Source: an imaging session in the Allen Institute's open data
# In a still mouse, gratings can make visual interneurons beat together

For the first eight minutes of this session the mouse ran, and the inhibitory neurons of its primary visual cortex answered drifting gratings smoothly. Then it stopped. On about three still trials in ten, a grating now set most of the inhibitory population pulsing in unison, four to five times a second. The stimulus set the tempo, although the beat did not copy the stimulus. Nine deep cells stood apart: they responded powerfully when the rhythm was absent and lost three quarters of that response when it was present.

Beneath the rhythm lay a second surprise. Stronger gratings made four in five of these interneurons less active.

## The circuit and the experiment

Cortical inhibition comes from several families of cells. Parvalbumin cells inhibit the cell bodies of excitatory neurons, and somatostatin cells inhibit their dendrites and other interneurons. VIP cells mainly inhibit somatostatin cells, and layer 1 has interneurons of its own. These families are usually recorded one at a time. Here the fast calcium indicator jGCaMP8s was targeted to all inhibitory neurons, so they can be compared at the same instant. The price is that no cell's family is known.

The sample is 522 cell bodies from a five-month-old male mouse. They lay in eight planes, each 400 µm wide, from 37 to 322 µm deep, which spans layer 1 to about the top of layer 4. Each plane was imaged 9.5 times a second. Because pairs of planes were visited in turn, activity shared across depths was sampled 38 times a second.

The mouse had no task. It watched 1,096 gratings moving in eight directions, each shown for 2 s and followed by 1 s of grey. One kind of block varied contrast from 5 to 80% at a drift rate of 1 Hz. The other varied drift rate from 1 to 15 Hz at 80% contrast. Each kind ran twice, with six minutes of grey screen at half time. The logged stimulus times were 20 s early and were realigned to within some tens of milliseconds. Each grating's settings were inferred from numbered conditions, and the 8 and 15 Hz labels rest on that order alone.

Responses below are in points, meaning percentage points of fluorescence change (ΔF/F) from the grey just before the grating. Uncertainties are standard errors across trials.

## 1. Gratings start a rhythm only in the still mouse

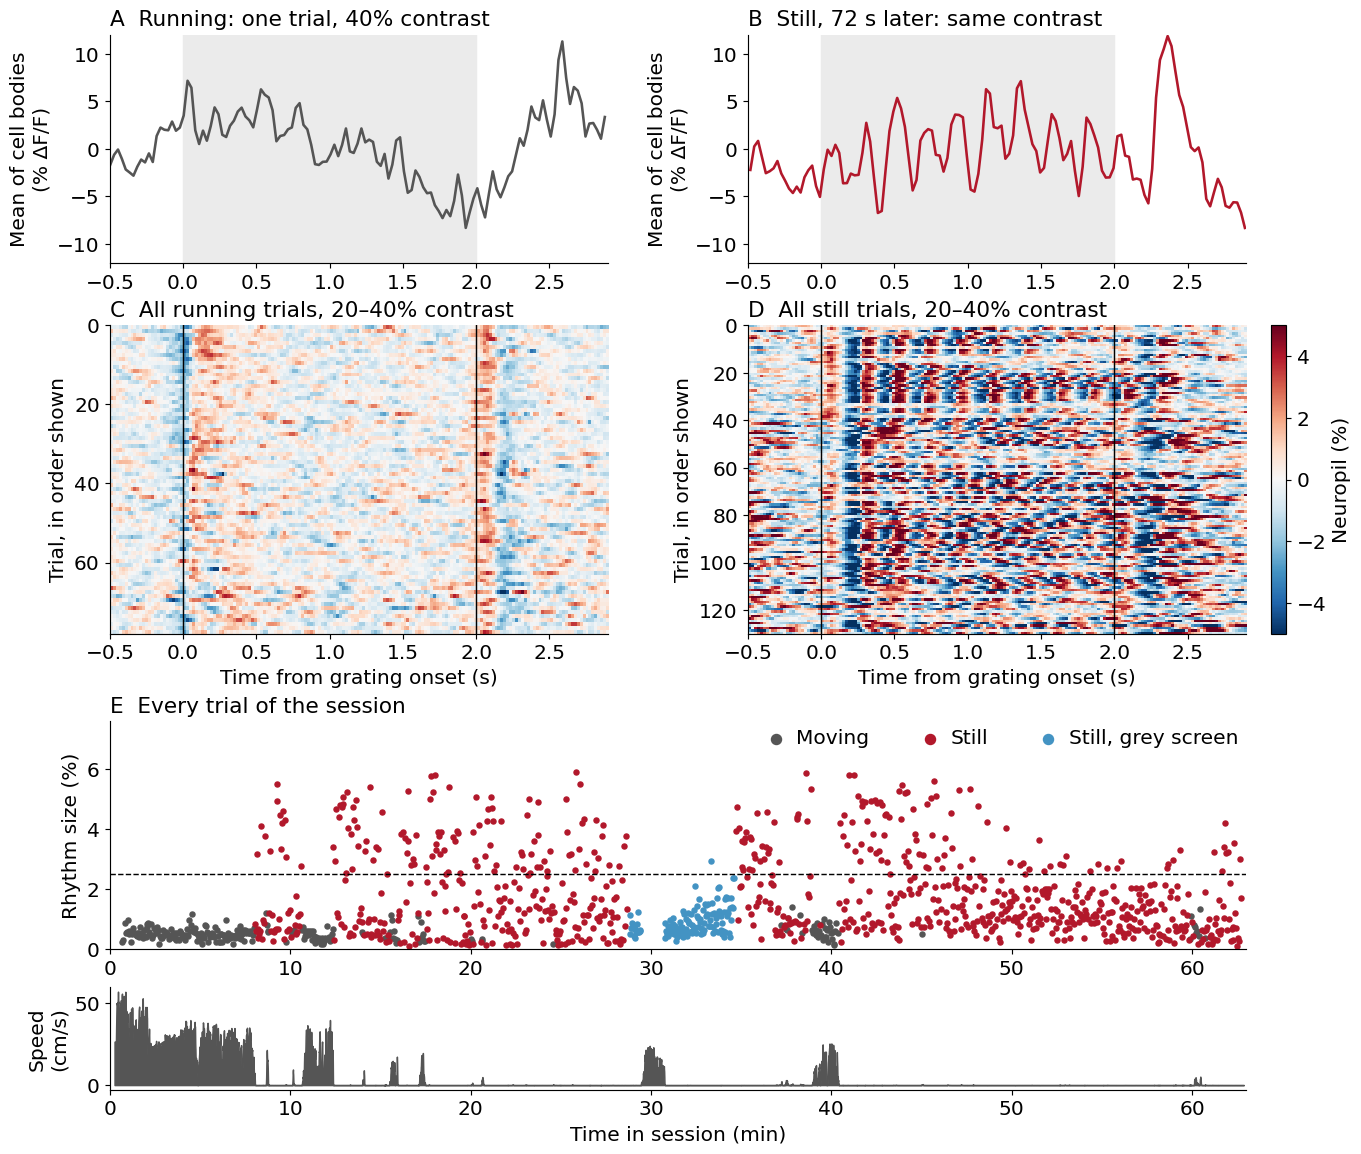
In the still mouse, a grating produced a brief rise in the population, then a sharp dip at about 0.2 s, then a rebound. On many trials dip and rebound repeated at a median of 4.6 Hz, often for the whole grating (panels B and D, shown with slow changes removed). The rhythm died within about half a second of the grating's end.

A trial counts as rhythmic here if the neuropil, the mesh of inhibitory axons and dendrites between the cells, oscillated with an amplitude above 2.5% of its brightness. That happened on 246 of 840 still trials and on none of 222 running trials, where the largest amplitude was 1.3%. Stillness alone was not enough. Only 1 of 134 still, two-second stretches of grey screen qualified. Most running came in the first block, but the rhythm did not simply appear with time, for it vanished whenever the mouse ran again (panel E).

Other work has described visually evoked 3–5 Hz oscillations in the membrane potential of mouse visual cortex neurons (Einstein et al., 2017), and similar oscillations evoked by familiar stimuli (Gao et al., 2021). Gao and colleagues note that earlier studies also found them during movement or high arousal. In this mouse none was detected during running.

The likely mechanism is a loop in which a volley of excitation triggers a pause, and the pause ends in a rebound that starts the next cycle. The rhythm has been tied to the loop between thalamus and cortex (Nestvogel and McCormick, 2022), but recurrent cortical connections can also produce it in a model (Gao et al., 2021). This session cannot choose between them.

## 2. Most interneurons share one phase

Cell families that inhibit one another might be expected to take turns. These cells did not. Of the 522, 463 (89%) were locked to the rhythm measured at other depths. Of those, 97% peaked within 30 ms of the common beat, in a cycle lasting about 220 ms. Only one cell was closer to the opposite phase.

The rhythm was twice as large at depth, with a median amplitude of 4.4 points at 280–322 µm against 2.1 points at 162 µm and above. The three deepest planes also led the three shallowest by about 11 ms, with the earliest peaks at 233–280 µm. That order roughly fits a drive that arrives at depth and spreads upward, although differences in how cells handle calcium could produce so small a lag.

Such uniformity raises the suspicion of an artefact. But the beat began at a fixed time after the grating, and the running wheel showed no extra vibration on rhythmic trials. Stray light from the neuropil matters more, since for its brightness the neuropil oscillated more strongly than most cell bodies. Even with the whole neuropil signal removed, 61% of all cells still beat in phase, so the true share probably lies between that and 89%.

The simplest reading is that the interneurons gain and lose a common excitation on each cycle. No imaged group bursts during the pause, although slow inhibition released at each peak, or interneurons in deeper layers, could still impose it.

## 3. The stimulus sets the tempo

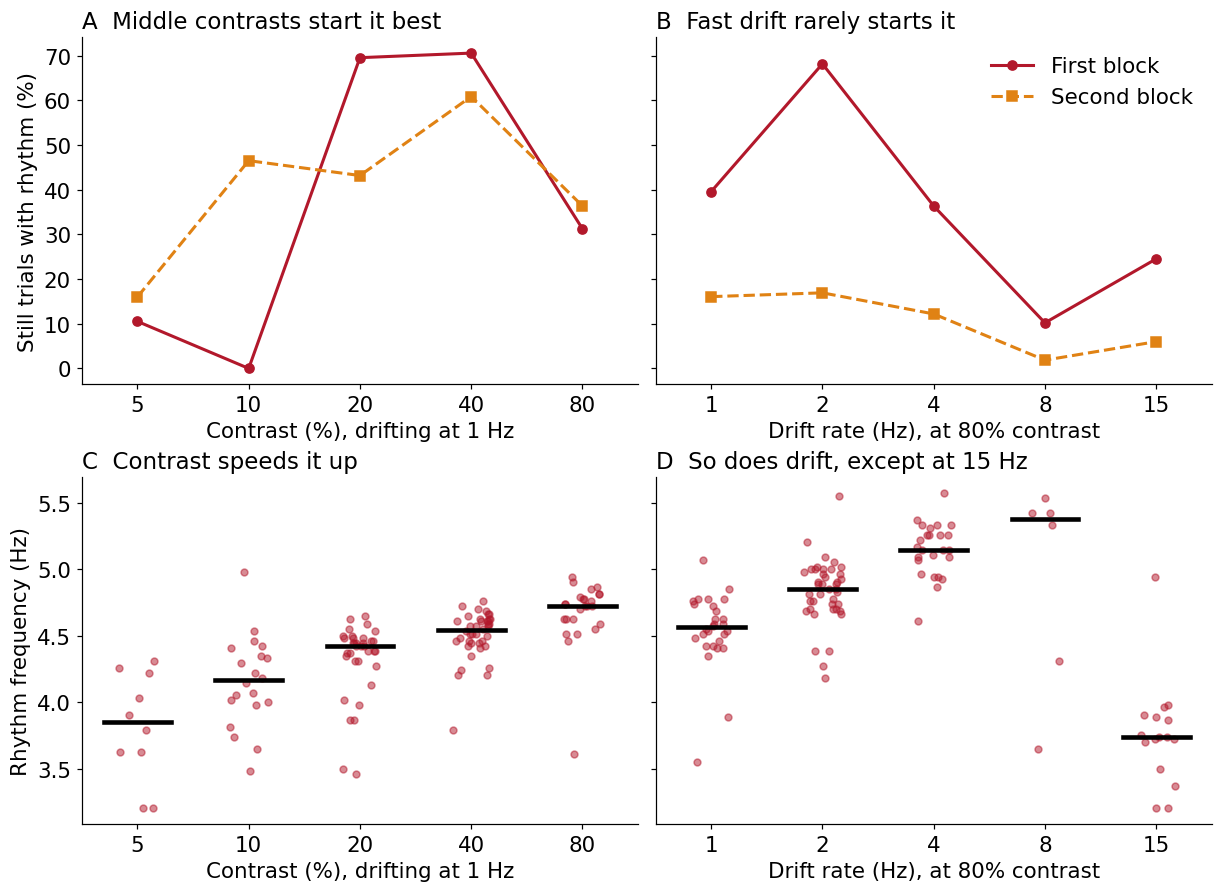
Middle contrasts started the rhythm best. It appeared on 14% of still trials at 5% contrast, 63% at 40% contrast and 35% at 80% contrast. Among drift rates, 2 Hz was most effective (38% of trials) and 8 Hz least (6%).

Its frequency rose steadily with contrast, from 3.9 Hz at the faintest to 4.7 Hz at the strongest (rank correlation 0.71 over 130 trials), although all of these gratings drifted at 1 Hz. Faint gratings gave few and weak episodes, but the trend held among the largest episodes alone and in both blocks.

Faster drift also quickened the beat. Gratings at 1, 2 and 4 Hz gave rhythms of 4.6, 4.9 and 5.2 Hz, and the six episodes at 8 Hz had a median of 5.4 Hz. A 4 Hz grating, close to the circuit's own frequency, therefore failed to capture it. The exception was 15 Hz drift, at which the rhythm fell to 3.7 Hz over 16 trials. That is one beat for every four stimulus cycles, which may be true locking or coincidence.

This is how an internal oscillator would behave if stronger input shortened each pause. A plausible extension is that still stronger input prevents the pause altogether, which would explain why the rhythm is rare at 8 Hz.

## 4. Nine deep cells respond weakly when the rhythm is strong

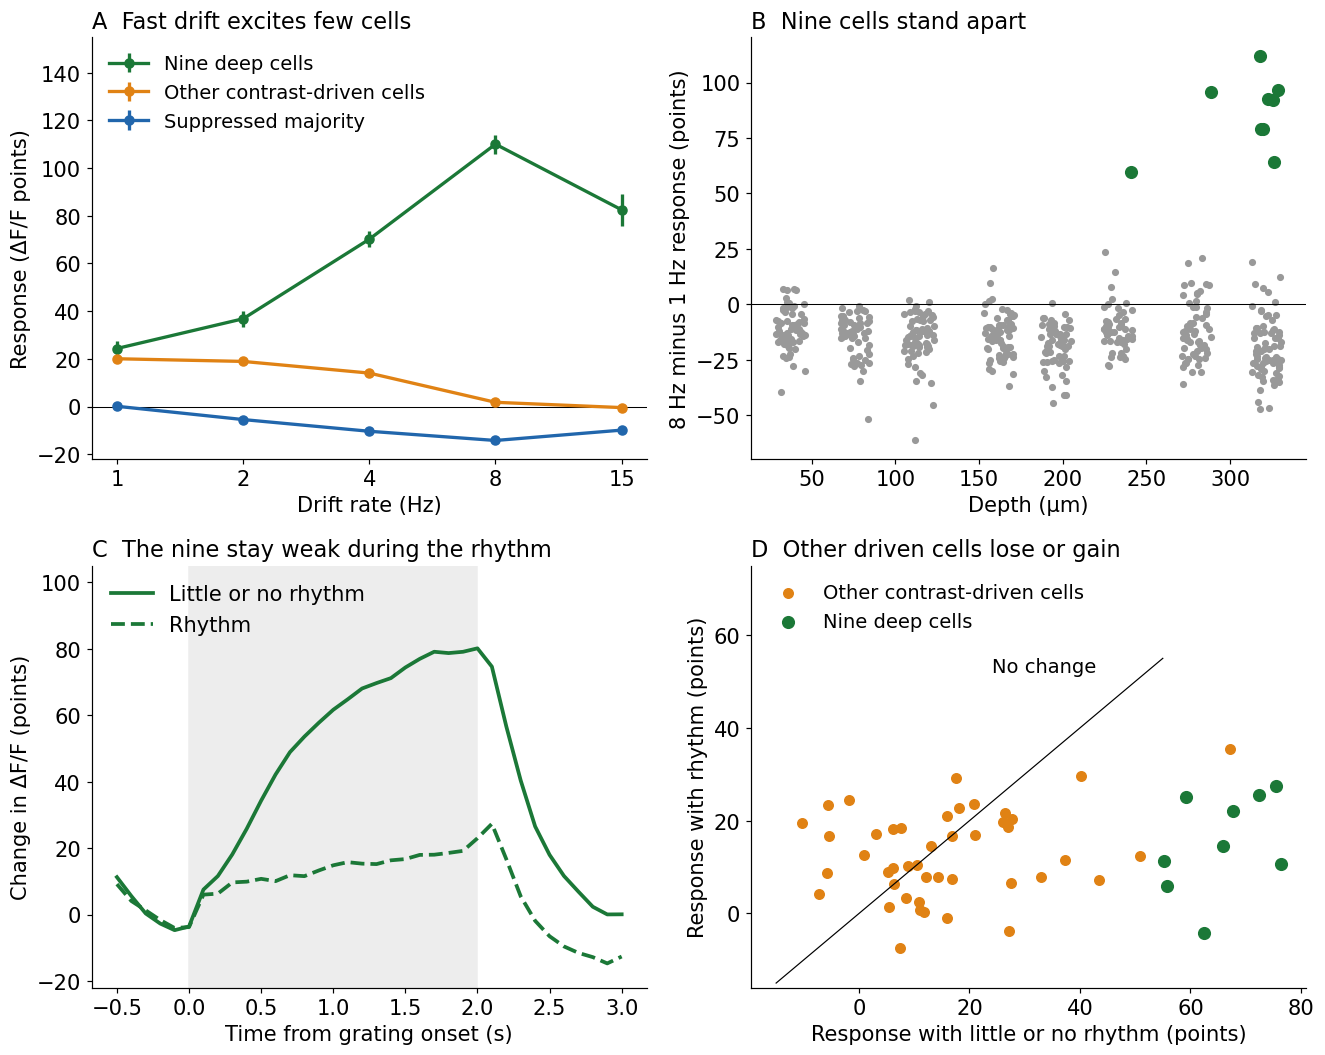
Gratings drifting at 8 Hz lowered the activity of 428 cells (82%) and raised that of only 25. Nine of these responded far more than the rest. Their mean response grew from 24 points at 1 Hz to 110 points at 8 Hz (a 24% rise in raw fluorescence, before neuropil subtraction), and at that rate it kept climbing throughout the two seconds. Seven lay in the deepest plane, one at 280 µm and one at 233 µm. The same nine had the strongest preference for fast drift in each of two blocks half an hour apart.

Their response fell steadily as the rhythm grew. In the still mouse, at matched contrast and drift rate, they gave 65 points on trials with little or no rhythm and 16 points on rhythmic trials. Raw fluorescence showed the same collapse, from 17% to 3%. The 45 other cells whose responses grew with contrast changed little on average, but only because they split. About 20 responded less on rhythmic trials and about 10 responded more (panel D), and each cell's change was much the same in both kinds of block (correlation 0.89).

The contrast blocks give an independent test, since they played no part in singling out the nine. There, eight of them were among the ten cells, out of all 522, that lost most on rhythmic trials. At 40–80% contrast the nine gave 89 points during running, 77 during stillness without the rhythm and 18 during stillness with it. Running thus added little when the rhythm was absent.

Their depth, liking for contrast and slow build-up suggest somatostatin cells, whose excitatory inputs are known to strengthen during sustained firing. That identity is a guess. If it is right, a pause five times a second might keep their input from building. Alternatively, these cells may hold the rhythm off when they are recruited strongly enough, or shifts in arousal may govern both. The two kinds of trial had begun to diverge within 0.3 s, too early to tell cause from effect.

The rhythm did not erase the population's information about the stimulus. At 10% contrast and above, the direction of a grating could be read from the interneurons' activity on 88% of held-out trials, where chance is 12.5%. Accuracy on rhythmic trials was lower by only 2.5 ± 2.7 percentage points.

## 5. Contrast suppresses most interneurons

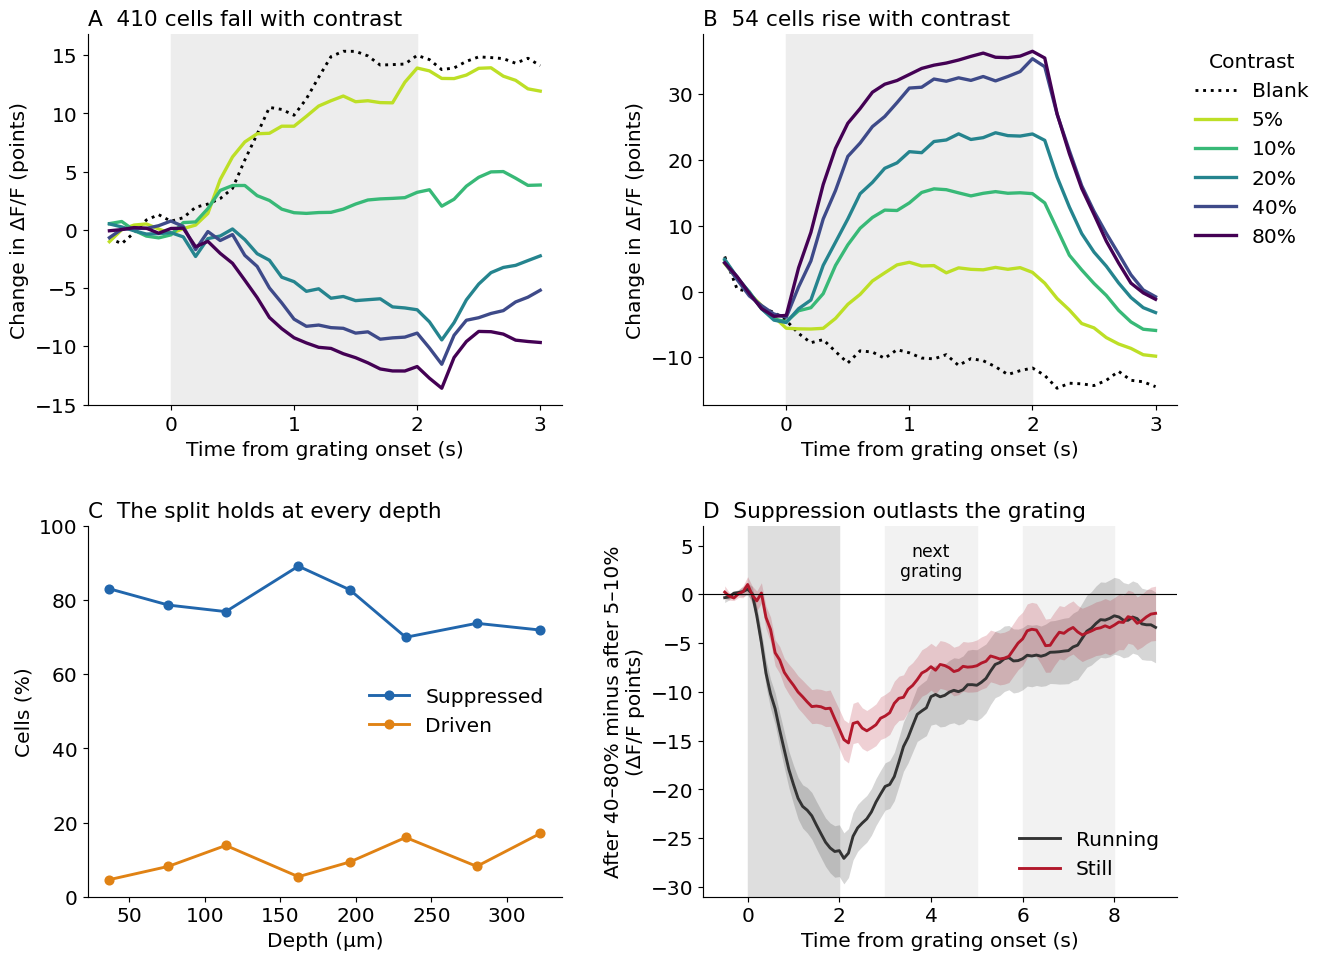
As contrast rose, the responses of 410 cells (79%) fell and those of 54 cells (10%) grew. Shuffled contrasts gave less than one such cell on average. Of the cells suppressed in the first contrast block, 93% leaned the same way in the second, as did all of the driven cells. Suppressed cells made up at least 70% of every plane.

The suppressed majority rose by 10 points during a 5% grating and fell by 9 points during an 80% grating. It is tempting to say that they prefer faint stimuli. Yet on the 12 occasions in these blocks when a grating was omitted, they rose just as much, by 12 ± 4 points (panel A). Their average rise is probably mostly recovery from earlier gratings. Some did detect the faintest grating, however: 43 of them, nearly all in the upper 200 µm, were selective for its direction, and 33 of those preferred the same one. The driven minority also detected 5% contrast, and their response grew from 3 points there to 33 points at 80%.

Running doubled both effects. The majority's swing from lowest to highest contrast was 29 points during running and 14 during stillness. The minority's response at 80% was 51 against 24 points. Strong gratings also slowed the running mouse, but allowing for speed left the suppression unchanged. It was also present in raw fluorescence, so neuropil subtraction did not create it.

With the same kind of gratings, Millman et al. (2020) found that VIP cells respond to one direction at low contrast and are suppressed at high contrast, while somatostatin cells prefer high contrast. The 33 cells that shared a direction may therefore be VIP cells. A suppressed group of 79%, however, is far too large to be VIP cells alone. Strong gratings may withdraw excitation from several families at once, or the driven minority may inhibit them all.

Timing fits the second idea. During running, strong gratings brought the driven cells to half their response in 0.3 s. The majority first rose slightly and reached half their suppression only at 0.75 s, although calcium signals fall more slowly than they rise. Trial-to-trial variation gives mixed evidence. A larger response in the driven cells went with deeper suppression during running (correlation −0.38), but the two groups rose and fell together during stillness (+0.43), and in raw fluorescence they did so in both states.

Arousal probably matters too. When the gratings stopped at half time, the majority brightened by about a quarter, half a minute before the mouse began to run. They then drifted back down over minutes while the screen stayed grey.

## 6. One grating shapes the next

Suppression outlasted its cause. After an 80% grating, the majority were 10 ± 2 points less active throughout the following grating than after a 5% one. Between the two highest and two lowest contrasts, the carry-over was 8 ± 2 points in the still mouse and 11 ± 3 in the running mouse (panel D of the last figure). One grating later it was no longer reliable. The contrast of the upcoming grating, which the cells could not know, had no reliable effect.

A slow indicator cannot easily explain this, because the same cells could recover quickly. An 8 Hz grating had pushed them down by 17 points by its end, yet half a second later they were within about 3 points of their starting level. During the next grating they were 4 ± 1 points more active after fast drift than after slow drift. Recovery was only partial, however, because every grating in these blocks was strong and the starting level was itself suppressed. When a grating was omitted, the cells climbed 12 ± 5 points above it. That is probably why an 80% grating at 1 Hz lowered them no further in these blocks. This hints at two processes, perhaps a slow adaptation of excitatory input and a fast inhibition that ends with the stimulus.

The circuit also kept a trace of orientation. When a grating repeated the previous orientation, the majority were suppressed by 4.4 ± 0.9 points less, most clearly when the direction repeated too. The rhythm also started less often, on 23% of still trials against 32% (p < 0.01 against shuffles). Both effects would follow if orientation-tuned excitatory cells adapt and deliver a weaker volley the second time. In the still mouse the driven interneurons showed no loss on repeats, which argues against their being the only route to suppression. During running they did lose 6 ± 1 points, though only after neuropil subtraction, so they may contribute in that state.

## 7. The rhythm fades during long rest

The rhythm was most likely about a minute after running. Effective gratings, those of at least 20% contrast drifting at 4 Hz or less, started it on 41% of trials in the first 30 s of rest and on 60% at 30–100 s. They did so on only 14% of trials beyond ten minutes, all from a single rest in the last block. Between the first and second drift-rate blocks, identical gratings fell in effectiveness from 47% to 15%.

The cells had not stopped responding. The initial dip still occurred on 81% of still trials in the last block, the nine deep cells responded at least as strongly as before, and the focal planes had moved by less than 4 µm. Slower, irregular fluctuations of about 1 Hz had grown by more than half, but they were already as large just after half time, when the rhythm was still common.

A reasonable guess is that the rhythm belongs to a middle level of arousal, with running too alert for it and long rest too drowsy. After a short movement near the end, it returned on 6 of 18 effective trials, against 19 of 141 earlier in that block. Those are few trials, and the longest rest came last, so habituation over the hour remains a rival.

## What one session can say

These results come from one patch of cortex in one mouse, without pupil measurements, electrical recordings or excitatory cells. Calcium signals probably understate brief firing, so fewer active interneurons need not mean proportionally less inhibition. Within those limits, the session shows that the same grating can leave a still mouse's inhibitory network anywhere between two extremes. At one, a few deep cells build up a strong, sustained response. At the other, those cells stay weak and most of the population pulses together.

